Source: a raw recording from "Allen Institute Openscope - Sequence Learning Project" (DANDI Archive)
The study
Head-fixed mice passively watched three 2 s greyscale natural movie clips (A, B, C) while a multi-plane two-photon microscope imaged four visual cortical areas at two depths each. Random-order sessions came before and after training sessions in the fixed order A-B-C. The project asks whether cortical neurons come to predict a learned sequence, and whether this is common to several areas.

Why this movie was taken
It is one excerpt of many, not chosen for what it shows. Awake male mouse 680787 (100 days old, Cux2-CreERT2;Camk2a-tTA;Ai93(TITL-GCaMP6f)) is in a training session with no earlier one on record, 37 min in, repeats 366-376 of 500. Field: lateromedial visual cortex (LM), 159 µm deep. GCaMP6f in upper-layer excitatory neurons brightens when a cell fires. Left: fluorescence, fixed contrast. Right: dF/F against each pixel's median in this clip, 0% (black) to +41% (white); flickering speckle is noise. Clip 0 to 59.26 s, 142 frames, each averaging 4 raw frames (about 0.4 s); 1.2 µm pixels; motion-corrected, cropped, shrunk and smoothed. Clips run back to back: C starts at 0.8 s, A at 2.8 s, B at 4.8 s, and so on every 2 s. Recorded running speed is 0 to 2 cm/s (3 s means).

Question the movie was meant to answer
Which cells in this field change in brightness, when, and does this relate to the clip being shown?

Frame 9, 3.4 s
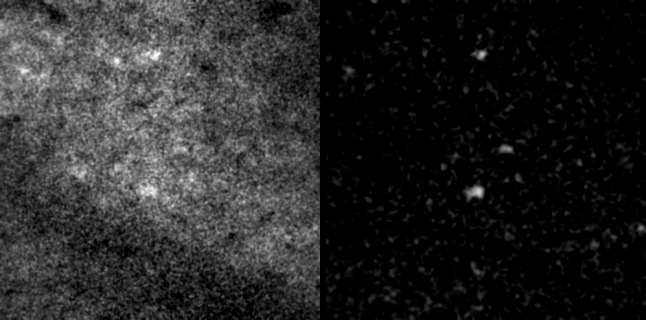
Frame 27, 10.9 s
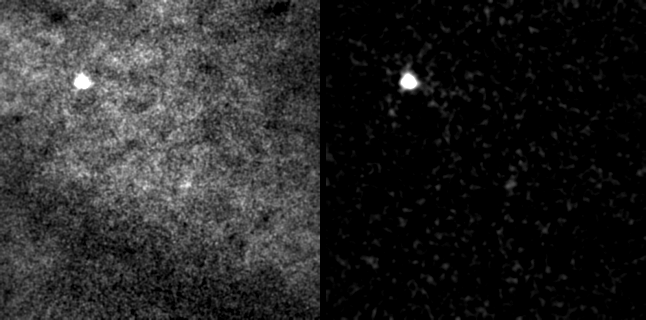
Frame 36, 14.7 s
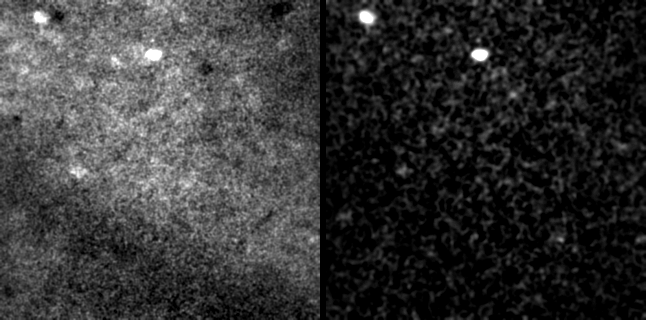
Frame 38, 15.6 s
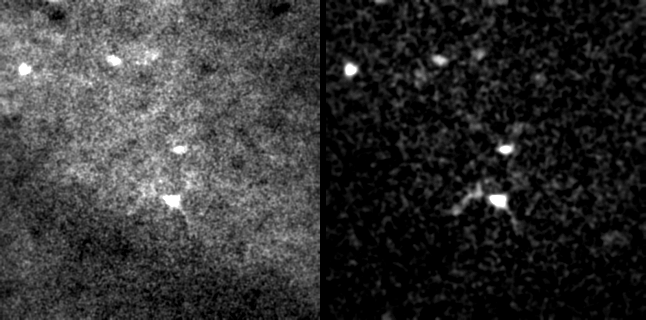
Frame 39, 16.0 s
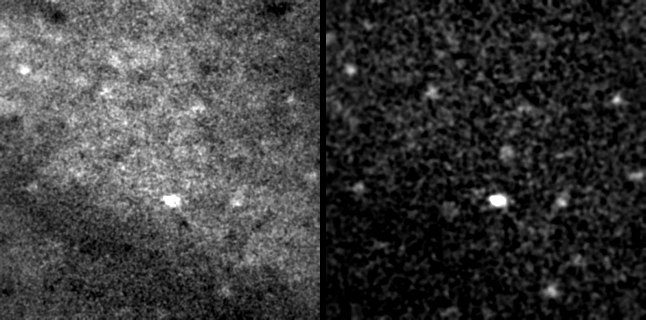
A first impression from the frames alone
One neuron fires around every C-to-A switch, sometimes before A appears. Seen: the upper cell brightens within about 0.3 s of all ten C-to-A switches, in some passes just before A starts (2.5, 14.7, 44.6, 56.7 s). The summary adds that, in a later random-order session, it fired after C whatever followed. Inference: it is either tuned to C's last images or carries a learned signal at the end of C. It is the best prediction candidate here because it does not need A's images, but a plain image preference is simpler.

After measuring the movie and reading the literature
A neuron tuned to one clip's last images
One mouse visual-cortex neuron that lights up at the switch from clip C to clip A also lit up at all six endings of C in a random-order session, whether A, B or a blank screen came next, so it most likely responds to the end of C; whether it did so before training could not be tested.

One test comes first because it could not be run: how this cell answered clip C before any training. The available random-order session follows three days of A-B-C training, so learning is not fully excluded.

The observation holds with two limits. The cell at (153,53) brightens at C-to-A switches, clearly at 8 of 10 and weakly at 26.8 and 32.8 s, and never at A-to-B or B-to-C. Motion and a nearby cell do not explain it. But frames average 0.42 s, and the record does not say whether times mark the start or middle of a frame. If the start, the 'early' frames include A's first tenths, so firing before A is not shown directly. What is firm is that the cell leads an A-preferring neighbour by about 0.3 s. Averaging could therefore make firing look early; it could not create the repeat at every C ending. Each movie is a 59 s excerpt, so counts are small.

The deciding comparison is the random-order session of the same mouse, where the cell was found by its surroundings (r=0.86). It fired at 6 of 6 C endings (2 before A, 3 before grey, 1 before B), at 0 of 24 other transitions, and at 0 of 7 A onsets that did not follow C. This survived changes in the measuring region, with one extra event in each of two large displaced regions. Onset relative to C's end matched that in fixed order. So A was neither needed nor sufficient.

Three measurements count against a simple image preference. In this mouse 13-15 of 65 regions favour C endings, against 0-4 for any other stimulus's end or onset; this may reflect strong final images or learning. In a no-training V1 movie it was 1 of 107, but mouse, area and depth differ. And in a later training session the cell responded at only 6 of 10 switches, 0.12 s earlier. That shift is not secure: two of four other cells were also early, a paired test gave p=0.125, and the next day's random session did not keep it.

My explanation, for this one cell, is an ordinary movie-field at the end of C (about 87%). The cause is inferred; the clip images were not available.

The nearest opened paper, PMC10619982, shows that 97% of thalamic and visual cortical neurons tested have such preferred segments. PMC8397750 shows these keep time while gain changes. PMC10849505 found cells peaking before transitions more often after training, but ramping already at baseline. What is left as new is small: one LM case whose timing did not change with predictability. No source paper was found.

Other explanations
- Learned signal issued automatically at C's end (about 8%). For: trained mouse; the C-end excess above. Against: present before grey (3 of 3) and B (1 of 1) as well as A (2 of 2), with overlapping sizes; timing no different when A was certain. Not excluded.
- C-offset response (about 3%). Against: several frames labelled 0.1-0.3 s before the switch are bright and start-label onset is about 0 s. Timing is limited by 0.42 s frames.
- Generic change response (about 1%). Against: silent at all 24 transitions not following C.
- Response to A's onset (under 1%). Against: 0 of 7 A onsets not after C; 4 of 4 C ends followed by grey or B.
- Motion, neuropil or neighbour bleed (under 1%). Against: checks.
- Onset moving earlier with training. Measured earlier in the later session (-0.12 s), but the paired test has p=0.125 (n=5); of four other cells matched at corr>0.8, two are 0.2 s early, one unchanged, one 0.1 s late; the random session a day later is at -0.06 s. Not supported, not excluded.

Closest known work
- PMC10619982 (Purandare & Mehta 2023; opened, passages read), the nearest. Same: 97% of LGN, V1 and AM-PM neurons in passive mice fire in particular movie segments; latency 74 ms (V1), 91 ms (AM-PM). Differs: no LM, no A-B-C training. Left as new: one LM cell with a field at a clip's end, unchanged by whether the next clip was predictable.
- PMC8397750 (Xia et al. 2021; opened, passages read). Same: L2/3 cells show episodes fixed in movie time with gain changing over weeks. Differs: V1, GCaMP6s, no sequence manipulation.
- PMC10849505 (opened, passages read). Same question: after training more V1 cells peak at onset or just before the next transition, which favours the rival here; but ramping before the next sequence was already present at baseline. Differs: gratings, V1, baseline and omissions included.
- PMC12696618, PMC10860604, PMC9981605: not opened, openings seen only; related sequence or expectation studies.

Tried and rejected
- Earlier onset with training: measured but dropped as a finding (see rivals).
- Deciding the frame-label convention from the A-locked cell: failed; +0.34 s start-label becomes a still plausible 0.13 s with mid-bin labels.
- No-training movie as control (rec_16015364): 1 of 107 ROIs for C ends, but different mouse, area and depth, only 5 C ends. Its best candidate missed 2 of 5. Uninformative for this cell.
- Corner cell as a partner: not sustained in later sessions.
- Size by next stimulus: 2 A, 3 grey, 1 B; too few to test.
- C-end excess across the field: real in counts, but the ROI p values are nominal and the cause is untested.

